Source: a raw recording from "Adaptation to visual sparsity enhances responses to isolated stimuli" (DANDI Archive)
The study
The authors image genetically targeted neurons of the motion-vision pathways in the optic lobe of living, head-fixed flies by two-photon microscopy while light and dark patterns are shown. They ask how ON (brightening) and OFF (darkening) pathway neurons adapt to stimulus sparsity, that is, whether contrast changes are rare and isolated or dense.

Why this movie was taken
It is one of many recordings collected across cell types and indicators, not selected for what it shows, and may be uneventful. Mi1 neurons (ON-pathway medulla cells) express iGluSnFR (R19F01_iGluSnFR; brighter = more glutamate reaching the cells) in a female aged 2-7 days. One plane, 930 nm excitation. Top: fluorescence. Bottom: difference from each pixel's median in this clip (grey none, white brighter, black dimmer). First minute of 15 min, 0 to 59.62 s, 156 frames, each averaging 5 raw frames (about 0.38 s, assuming 13 frames/s; the file also carries a conflicting rate of 3). Images are background-subtracted and smoothed, the bottom panel more heavily. Stimulus identity and times, scale and orientation are not recorded. Speckle is photon noise; paired black and white edges may be tissue motion; faint stripes may be stray stimulus light. Bleaching is uncorrected.

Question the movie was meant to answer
Does the glutamate signal at Mi1 neurons change during visual stimulation, and if so where, when and in which direction?

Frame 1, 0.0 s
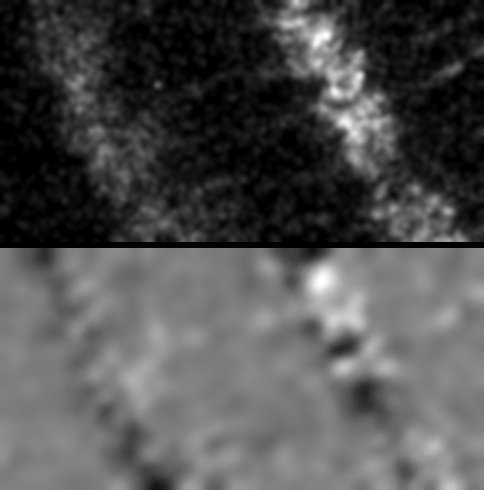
Mi1 neurons are columnar cells, one per visual column, that carry brightening signals through the medulla to the direction-selective T4 cells. Each sends a thin neurite across the medulla and branches in a few layers, known from other work to be chiefly M1, M5 and M9-10. Here neighbouring Mi1 arbors merge into two bands, one bright and knotted, the other dimmer and diffuse, with only faint processes between and beside them. Which layers these are cannot be settled without orientation.

iGluSnFR on the Mi1 membrane reports glutamate arriving from other cells, not Mi1's own activity. A major known source is L1: photoreceptor histamine inhibits L1 in light, so its glutamate release falls. Because glutamate inhibits Mi1 through the chloride channel GluClα, that fall helps relieve Mi1 of inhibition. Brightening should therefore probably dim the sensor where L1 dominates, though other glutamatergic inputs could differ.

At this moment, both arbors sit in glutamate sufficient to show them, or simply carry enough sensor; brightness cannot separate the two. The difference from the median alternates lighter and darker patches along the bright band, and the dim band is darker along one flank and lighter along the other. That pairing suggests slightly displaced tissue more than a glutamate response, so no visual response can be claimed yet.

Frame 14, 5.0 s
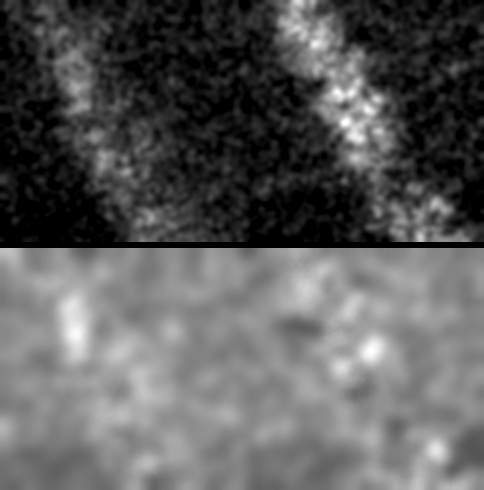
The Mi1 arbors in the dimmer layer probably received less glutamate near 4.2 s and then more by 5.0 s. The signal falls by about a quarter along the whole length of that band, without the matching lighter flank seen at the start. By 5.0 s it has not merely recovered: the whole band lies above its median, by about a fifth on average, most strongly in one stretch toward its upper end. The brighter layer shows no such fall and keeps mixed light and dark patches, as expected if the tissue shifts slightly under its knotted arbors.

Speckle across the unlabelled neuropil rises with the dip, probably because stray stimulus light reaches the detector, so a brighter stimulus may have begun between 3.5 and 4.2 s. A fall in L1 glutamate would explain the dip, and the rebound would fit light ending late in the last frame, where speckle is only starting to drop. The neighbouring unlabelled neuropil does not follow the band, so uneven stray light explains little of it. Still, one dip and one rebound need to recur before they count as a response.

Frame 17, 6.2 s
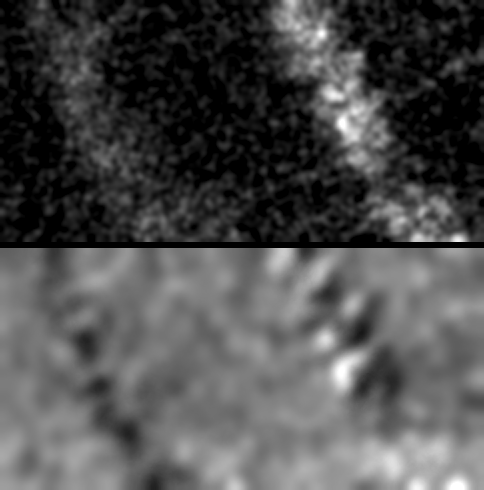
The Mi1 arbors in the dimmer layer may be seeing glutamate stay raised for a moment and then fall again. The lift present at 5.0 s persists along most of the band at 5.4 s, as background speckle drops, returns near the median by 5.8 s, and gives way to a fall along the whole length at 6.2 s, when speckle rises again. If the speckle tracks stray stimulus light, this is the order expected if L1 releases more glutamate after darkening and less after brightening.

The recurrence strengthens the earlier dip only modestly. The brighter layer at 6.2 s has light patches on the side facing the dimmer layer and dark ones opposite, so its tissue has probably shifted. A sideways shift of that size would redistribute signal within the dim band rather than lower its mean by a fifth or more, although a focus change could. Subtraction of stray light alone also fits less well, because the dim band had already risen at 5.0 s while speckle was still high.

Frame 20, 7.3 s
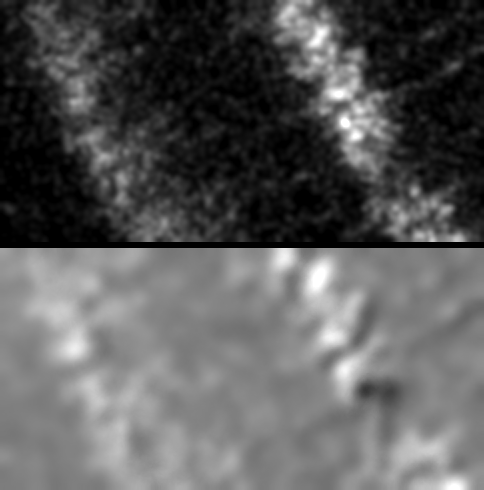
Glutamate reaching the Mi1 arbors of the dimmer layer probably rises at the end of this interval. Those arbors stay below their median at 6.2 and 6.5 s, recover patchily by 6.9 s, then brighten along almost their whole length by 7.3 s, as background speckle falls sharply. No matching dark flank appears, so sideways movement alone explains this poorly, though a focus change remains possible.

This repeats the pairing seen near 5.4 s. If less speckle means a darker stimulus, the likely sequence is that photoreceptors release less histamine, L1 is freed from inhibition, and its glutamate reaches Mi1, where GluClα would help hold this ON cell down. The step within about one frame suits a fast sensor, but L1 is not identified here as the source.

The brighter layer is less clear: light patches outnumber dark ones at 7.3 s, but many were already present at 6.5 and 6.9 s, and dark patches persist beside them. It may share the rise, with displacement obscuring it.

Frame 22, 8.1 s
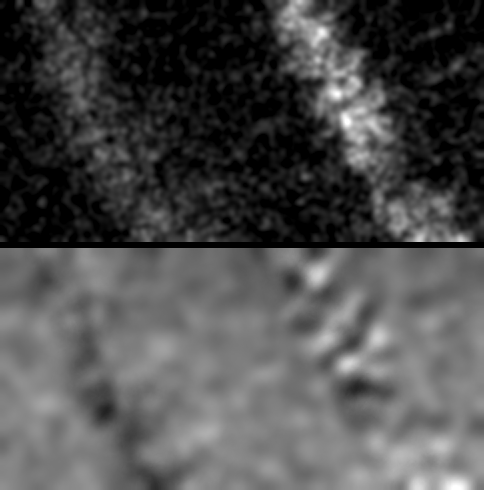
Glutamate at the Mi1 arbors of the dimmer layer probably falls back, in two steps. By 7.7 s most of that band has returned close to its median, with a few darker patches, while background speckle is still low; by 8.1 s speckle is rising and a dark strip runs down much of the band, sparing part of one end.

The second step is the third dip to accompany raised speckle, again the direction expected if brightening reduces L1 release. The first step precedes the speckle rise, so it is probably release sagging after a transient dark response. Thin processes crossing between the layers, probably Mi1 neurites, show up more clearly at 7.7 s, but they do so because photon noise is lower, and the brighter layer has hardly moved since 7.3 s, so a change of imaged plane is not needed to explain the loss.

The brighter layer keeps its mixed light and dark patches throughout, with no coherent fall below its median.

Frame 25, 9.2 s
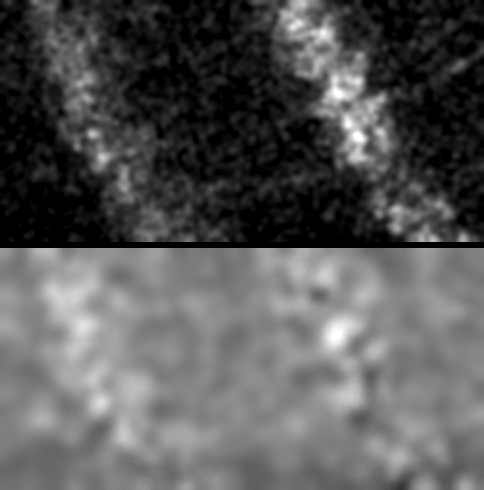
Glutamate reaching the Mi1 arbors of the dimmer layer probably stays low for about 0.8 s, then rises abruptly. Much of that band remains below its median at 8.1, 8.5 and 8.8 s, then brightens along most of its length by 9.2 s as background speckle falls; the stretch at its far end returns only to about its median. Because iGluSnFR signals fade within about a tenth of a second in other tissue (PMC7255799), the persistent dip suggests maintained low release rather than slow sensor recovery.

This is the third such rise, and the timing is regular: rises near 5.0, 7.3 and 9.2 s, dips starting near 4.2, 6.2 and 8.1 s. A cycle of about 2 s, shared with the speckle, favours an alternating light-dark stimulus driving L1-like release that rises in darkness. Rhythmic movement is less likely but not excluded.

The brighter layer also gains light patches at 9.2 s, but several were there at 8.8 s and dark ones remain, so any shared rise is uncertain.

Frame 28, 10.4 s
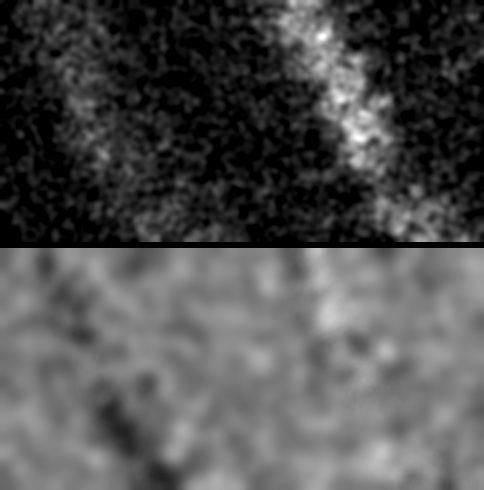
Glutamate at the Mi1 arbors of the dimmer layer probably declines through the low-speckle phase, then drops further when speckle returns. Those arbors are still raised at 9.6 s, especially in one mid-band stretch; by 10.0 s only patches exceed the median, and at 10.4 s much of the band is below it. The decline before the speckle rise repeats the one at 7.7 s, suggesting a transient dark response: L1-like release may peak at darkening, then sag. The final drop is the fourth dip paired with raised speckle, and keeps the cycle of about 2 s within frame timing.

Movement complicates parts of this. At 9.6 s the brighter layer is dark on the side facing the dimmer layer and light opposite, so it has shifted, and at 10.4 s a light strip beside the dimmer band's darkest stretch suggests displacement there too. The brighter layer again shows no coherent fall.

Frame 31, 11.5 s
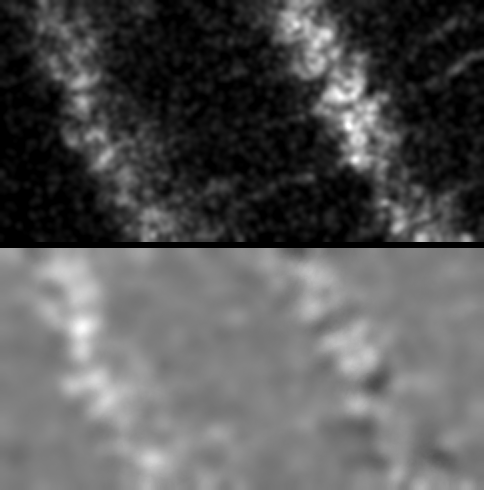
Glutamate reaching the Mi1 arbors of the dimmer layer probably stays low until 10.8 s, then rises for the fourth time as speckle falls. The dip is deepest at 10.8 s at one end of the band. By 11.2 s the arbors average near their median, the upper end already above it and some patches still dark, and by 11.5 s most of the band is above it, most strongly away from where the dip was deepest. The intermediate frame probably averages across the transition, so it does not show a slow rise.

Rises near 5.0, 7.3, 9.2 and 11.5 s fit a cycle of about 2 s and strengthen the case for dark-driven, L1-like release. Thin neurites are clear again at 11.5 s but show little lift above their median, as expected if they appear because noise is lower.

The brighter layer gains light patches in one half but keeps dark ones in the other, so a shared rise remains unproven.

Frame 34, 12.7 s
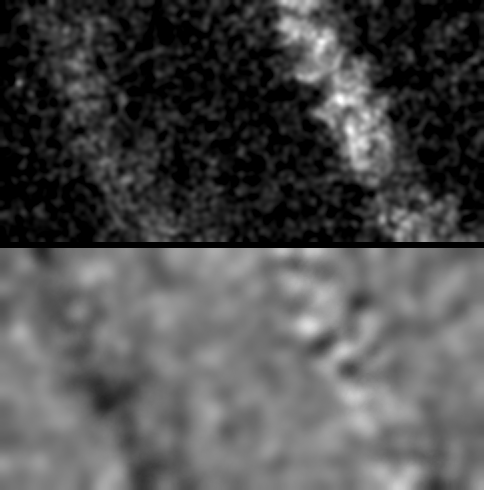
Glutamate reaching the Mi1 arbors of the dimmer layer probably falls for the fifth time, again sagging before the light-associated drop. At 11.9 s, with speckle still low, the band is raised less evenly than at 11.5 s, strongest in one mid-band stretch. By 12.3 s speckle is high and the arbors are patchy around their median; by 12.7 s much of the band is below it, deepest near the stretch that had been brightest. The 12.3 s frame may average across the transition, so a slow fall is not established.

Dips beginning near 4.2, 6.2, 8.1, 10.4 and 12.3 s keep the 2 s cycle, supporting L1-like release that peaks at darkening, sags, and drops in light.

The brighter layer has more light than dark patches at 12.7 s, so it does not share the fall. A uniform over-subtraction of stray light should have lowered both layers, though a local focus change could still contribute.

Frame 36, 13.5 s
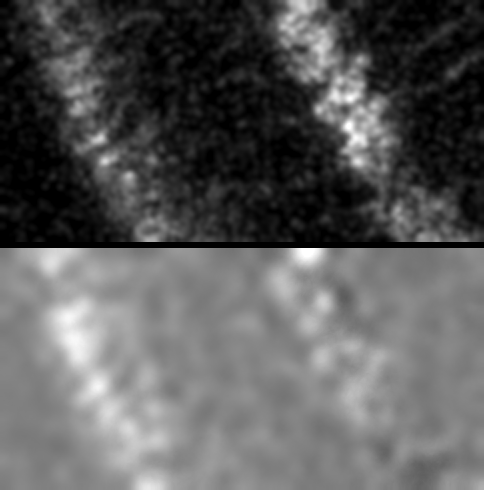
Glutamate reaching the Mi1 arbors of the dimmer layer probably rises sharply for the fifth time. The arbors stay modestly below their median at 13.1 s while speckle is high, then brighten along the whole band by 13.5 s, by more than half on average, as speckle falls, with no matching dark flank. Rises near 5.0, 7.3, 9.2, 11.5 and 13.5 s keep the 2 s cycle, and stray light cannot directly produce a gain just as it disappears. Dark-driven, L1-like release remains the best explanation.

The gain is concentrated in a row of knots, strongest in the upper half of the band. These may be arbors of neighbouring columns, all receiving glutamate within one frame, as a wide dark stimulus would produce.

The brighter layer is now mostly light, with only a few dark patches, its mean about 6% above its median and about 2% above the frame before. As a whole it has stood a few per cent higher in each rise frame so far than in the frame after, so a weak shared rise is probable. The far stronger change in the dimmer layer, despite its lower baseline, suggests the two layers differ in glutamatergic input.

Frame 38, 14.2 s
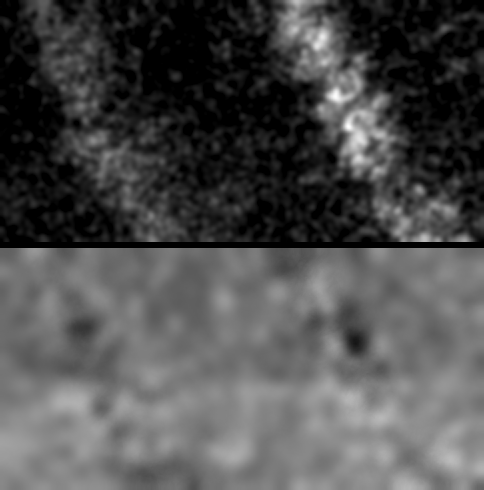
Glutamate reaching the Mi1 arbors of the dimmer layer probably falls steeply within one frame of its peak, before the light phase returns. By 13.8 s, with speckle still low, the bright knots have faded into a diffuse band and only modest patches exceed the median. This repeats the early sag of earlier cycles and fits L1-like release that peaks at darkening and then adapts. Paired light and dark edges in the brighter layer show that the tissue also shifted, so some of the loss may be a change in which arbors are in plane.

Speckle rises again by 14.2 s, on schedule, but a sixth light-associated dip is not clear. A compact part of the dimmer band is darker, while farther along it light and dark patches mix. Unlabelled neuropil shows the same dark-to-light division across the field, as uneven stray light would produce, so that pattern should not be read as a regional glutamate difference. The brighter layer also has mixed changes, including one strong dark spot, with no coherent response.

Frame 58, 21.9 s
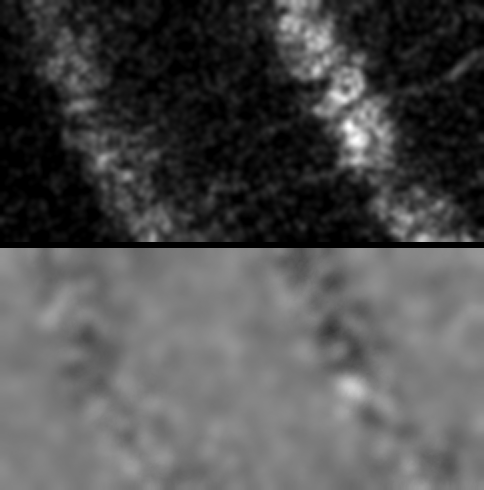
Glutamate reaching the Mi1 arbors of the dimmer layer probably goes through two more light-associated falls, then the alternation ends. Those arbors are clearly below their median along the whole band at 14.6 and 15.0 s, while speckle is high, brighten along most of it at 15.4 s as speckle falls, sag to the median by 15.8 s, and then show their deepest fall, by about a third, at 16.5 s, the seventh dip paired with raised speckle. This keeps the 2 s cycle and fits dark-driven, L1-like release.

The last return of darkness, near 17.3 s, brings only a recovery to slightly above the median, perhaps because that frame averages across the transition. From 17.7 to 21.9 s speckle stays low without interruption and the arbors stay near or slightly below their median, so the alternating stimulus has probably stopped. If the scene is now steadily dark, the absence of a lasting rise supports a transient dark response that adapts; bleaching could also lower the signal.

The brighter layer is briefly lighter at 15.4 s, hinting again at a weak shared rise. Its later dark patches shift, and sit beside a light knot at 18.1 and 21.9 s, as its ring-like arbors sharpen, so movement or refocusing probably dominates there.

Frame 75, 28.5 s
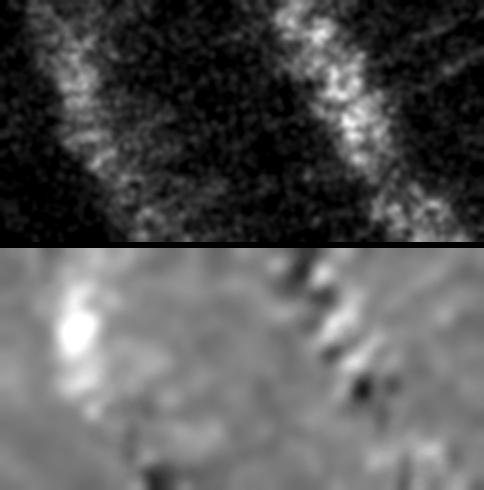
Glutamate reaching the Mi1 arbors of the dimmer layer probably dips and then rises column by column at the end of this interval. From 21.9 to 25.8 s those arbors stay near or slightly below their median, with no return of the 2 s alternation. They lift slightly at 26.5-27.3 s and darken along the whole band at 27.7 s. By 28.1 s the upper end has brightened by nearly half while the middle and far end are about a fifth below their median; by 28.5 s the peak has moved on to the upper-middle arbors and the fall is confined to the far end.

Earlier rises ran along the band within one frame, so this one probably follows something crossing the eye. A bright feature passing each column, with darkness returning behind it, would lower and then raise L1-like release in that order, and speckle rises slightly, as a small lit area would cause. The feature itself is not recorded.

Movement contributes in the brighter layer, which shows alternating light and dark edges at 28.5 s as the tissue shifts. A shift of that size would not change the dimmer layer's mean signal, and the fall and rise together favour glutamate, though a focus change could add to it.

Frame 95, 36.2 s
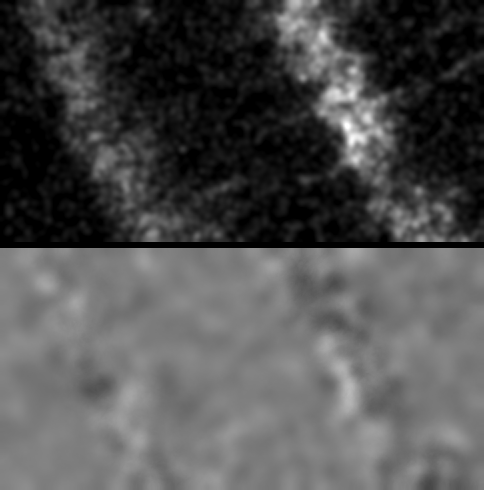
Glutamate reaching the Mi1 arbors of the dimmer layer probably completes its passage along the band. At 28.8 s the strong upper gain has collapsed and the far half, which was dark at 28.5 s, is now about a quarter above its median. A milder gain, up to about a quarter, then spans most of the band until 29.6 s and is gone by 30.4 s. With successive frames the order runs from the upper end toward the far end, as a feature moving across the eye would produce through successive L1-like release; a focus change could add to it but would not readily carry a fall followed by a rise.

The brighter layer also lifts at 28.8 s, over most of its upper half, so it may share the input weakly. It then returns to paired light and dark edges as the tissue stays shifted to about 30.8 s.

From 31.2 to 36.2 s the arbors stay near their median, with small mixed patches and a modest mid-band dip that recurs beside lighter arbors, perhaps reflecting slight displacement. The brighter layer also quiets, its remaining changes still mixed. No further coherent glutamate event is visible in either layer.

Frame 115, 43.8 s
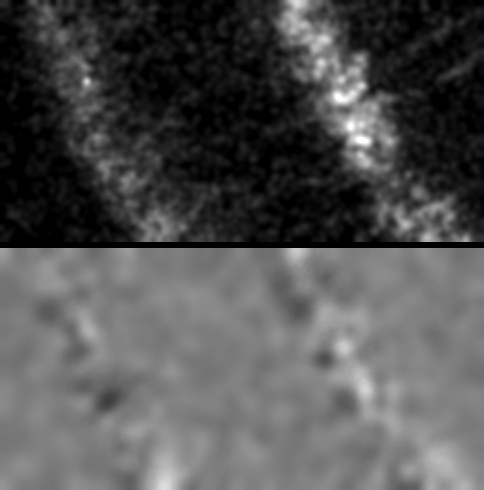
Glutamate reaching the Mi1 arbors of the dimmer layer probably dips and then rises column by column, this time from the far end toward the upper end. The band falls by about 15% at 37.7-38.1 s, leaving one dark spot in its lower half at 38.5 s. By 38.8 s arbors at that place are bright while those above are at or slightly below their median, and by 39.2 s the upper-middle arbors are raised by up to two thirds. The gain is weak at 39.6 s and gone by 40.0 s.

The tissue hardly moves during this second, so displacement cannot explain it. The order is opposite to the event near 28.5 s, while at each place the fall again precedes the rise. That fits a bright feature, with darkness behind it, crossing the eye in the other direction and driving L1-like release; a focal tilt would have to reverse in step with it.

The brighter layer's upper half also lifts at 38.8 s, by roughly a tenth, perhaps a weak shared input. From 40.8 to 43.8 s neither layer changes coherently: paired light and dark patches mark slight shifts, and a light spot at the dimmer layer's far end at 43.8 s could be one of them. No 2 s alternation returns.

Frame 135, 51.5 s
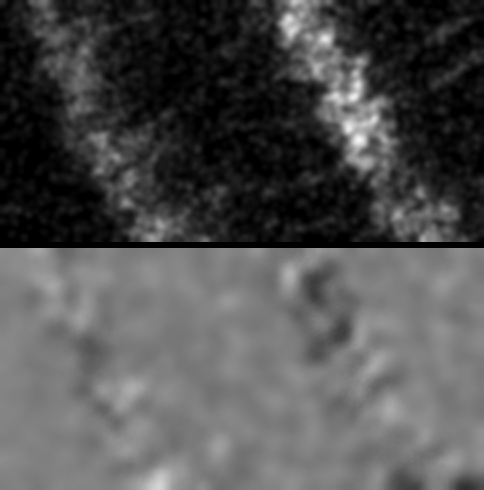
Glutamate reaching the Mi1 arbors of the dimmer layer probably falls and then rises in sequence from the far end toward the upper end. At 46.2-46.5 s the middle and lower arbors fall well below their median with no comparable light flank. At 46.9 s arbors in the lower half are bright, by more than half at the strongest knots, while the upper ones are dark; at 47.3 s the peak is upper-middle, and at 47.7 s only the upper end is bright and the middle and far arbors lie modestly below their median. The passage takes about 0.8 s with almost no tissue movement.

This repeats the direction seen at 38.8-39.2 s and reverses that at 28.1-28.8 s. A bright feature crossing the eye, with darkness returning behind it, would lower and then raise L1-like release column by column. A second, milder gain of about 10-20% covers much of the band from 48.5 to 50.8 s without clear travel and leaves mixed light and dark patches by 51.5 s.

The brighter layer's upper half also lifts, by roughly a tenth at 47.7 s, so a weak shared input is likely. Its other changes are mostly mixed light and dark patches, consistent with displacement.

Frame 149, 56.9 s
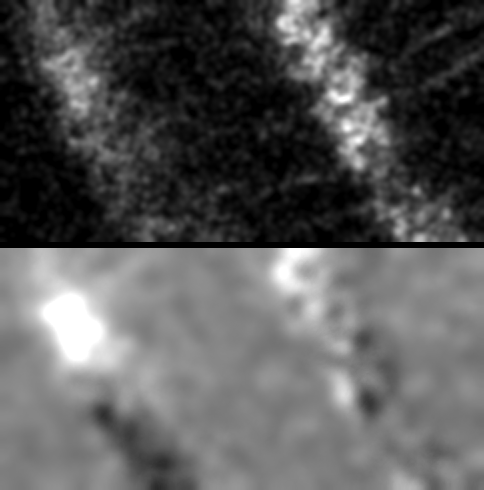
Glutamate probably rises sharply at the upper Mi1 arbors of the dimmer layer while it falls at those toward the far end. From 51.5 to 55.0 s that layer drifts slightly below its median. At 55.8-56.2 s a modest lift passes from the upper-middle to the middle and lower arbors as the upper end darkens. At 56.5 s the upper end has turned bright and the middle is dark; by 56.9 s the upper knots show the strongest gain so far, up to about three quarters, and the fall has reached the far end.

A fall followed by a rise thus moves along the band from the upper end, the direction seen at 28.1-28.8 s and opposite to that at 38.8-39.2 and 46.9-47.7 s. A bright feature crossing the eye, followed by darkness, would do this through L1-like release. The slight lift ahead of the fall could come from the antagonistic surround known for lamina neurons, as brightness approaches each column.

The brighter layer's upper end also lifts, but paired edges lower down show displacement. A tilt in focus could brighten one end and dim the other, but it would not explain falls and rises moving in sequence, so added glutamate is favoured.

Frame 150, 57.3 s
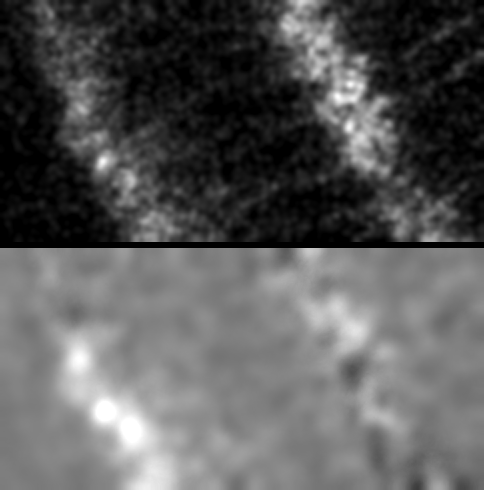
Glutamate probably falls at the upper Mi1 arbors of the dimmer layer and rises at their neighbours toward the far end, as if the input were passing from column to column. Within one frame the strong upper knots fade to near their median, while the previously dark stretch lights up at several discrete knots, by about half, probably arbors of neighbouring columns.

The same order appeared at 28.1-28.8 s, and the reverse order at 38.8-39.2 s and 46.9-47.7 s. A feature sweeping across the eye, in either direction, therefore explains the signal better than a stationary pattern. The fall just ahead of the rise at each place suggests its leading part is bright and its wake dark, so that L1-like release is first lowered and then briefly raised; surround antagonism could shape it too.

Knots in the brighter layer move only slightly, far less than the gain travels, so sideways displacement cannot carry it; a changing focal tilt remains possible but would have to reverse in step with the events. That layer's gain also passes from its upper end toward its middle, hinting at weak shared input, though mixed dark patches persist.

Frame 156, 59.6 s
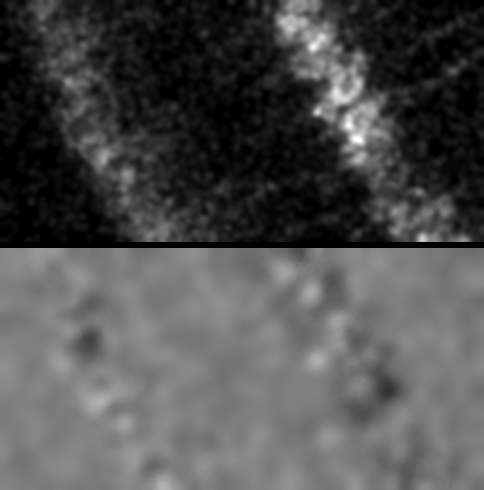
Glutamate reaching the Mi1 arbors toward the far end of the dimmer layer probably declines over about a second. Their strong gain is roughly halved by 57.7 s, weak by 58.1 s and gone by 58.5 s. In other tissue iGluSnFR signals fade within about a tenth of a second (PMC7255799), so release or clearance probably tapers off as L1-like input adapts after darkening returns to each column.

The gain fades largely in place. That is compatible with a feature that has already left these columns, since each column can keep a decaying tail after the dark wake arrives.

From 58.5 s the dimmer layer stays near its median. The brighter layer settles slightly below its median; by 59.6 s it is light on its inner side and dark on its outer side, and the dimmer layer's dark spot also has a light neighbour, so slight tissue displacement explains these better than glutamate. The brighter layer shows no coherent response in these last two seconds.

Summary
Mi1 neurons carry brightening signals to T4 motion detectors. In other work, L1 releases glutamate in darkness, which inhibits Mi1 through GluClα, and light reduces that release; iGluSnFR on Mi1 in layers M1 and M5 rises at light OFF and falls at light ON (PMC6845231). The sensor reports glutamate arriving, not Mi1 activity.

Mi1 arbors formed two layers. In the dimmer one, glutamate probably alternated about every 2 s through seven cycles: rises near 5.0, 7.3, 9.2, 11.5, 13.5 and 15.4 s as background speckle fell, and dips starting near 4.2, 6.2, 8.1, 10.4, 12.3, 14.6 and 16.5 s as speckle rose. If speckle marks stray stimulus light, release rose in darkness, often sagging before light returned.

By 17.7 s the alternation had ended. Four later events moved along the dimmer layer, each a fall followed by a rise: from the upper end to the far end at 28.1-28.8 and 56.5-57.3 s, and the other way at 38.8-39.2 and 46.9-47.7 s. The brighter layer mostly showed paired edges of tissue movement, clear at 0.0 and 59.6 s, with weak lifts at many of the same moments.

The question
Yes, with the stimulus itself inferred. Glutamate at Mi1 arbors changes during stimulation, mainly in the dimmer layer. From about 4 to 17 s it falls by about a quarter when the scene is inferred to brighten and rises by about a fifth to a third above its median when it is inferred to darken, the direction expected of L1. The rise at 13.5 s is clearest, running along the whole band without a dark flank. The later local events reach half to three quarters above the median; at 39.2 and 47.3 s the tissue hardly moved, so displacement does not explain them. Other recordings of the same cells in the same dataset show speckle cycles at the same times, and the three whose layers were compared also show the same four travelling events, in the same directions, which argues strongly for a shared stimulus rather than fly movement. The brighter layer rises weakly, by about 5%, when the light phase ends, and shows no consistent fall in light. Stimulus identity and times remain unrecorded, and focus changes may add to single frames.

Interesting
1. Glutamate fell before the light phase returned, near 5.8, 7.7, 10.0, 13.8 and 15.8 s. L1-like release may peak at darkening and then adapt, briefly strengthening inhibition of Mi1; L1 calcium likewise has a transient followed by a sustained part (PMC8967382). Confidence is moderate to high for the sag, moderate for its cause. Dark steps of varied length, with a static red fluorophore to correct movement, would test this.

2. The two Mi1 layers differed: the dimmer one changed several times more despite its lower baseline. In other work M9/10 gave only weak glutamate signals, rising to both ON and OFF (PMC6845231), so the brighter layer could be M9/10, but its sensor may instead be nearer saturation. Confidence is high for the difference, low for its cause. Identifying the layers, then silencing L1 while imaging both, would help.

3. Neighbouring arbors changed in succession, with the order reversing between events. This probably reflects a feature crossing the eye in different directions, bright in front with darkness behind, since each fall preceded its rise and speckle rose slightly. A slight lift ahead of the fall at 56.2 s could be an antagonistic surround. Confidence is high for the travel, moderate for the feature's polarity. Mapping each column's receptive field with synchronised bright and dark bars would test it.

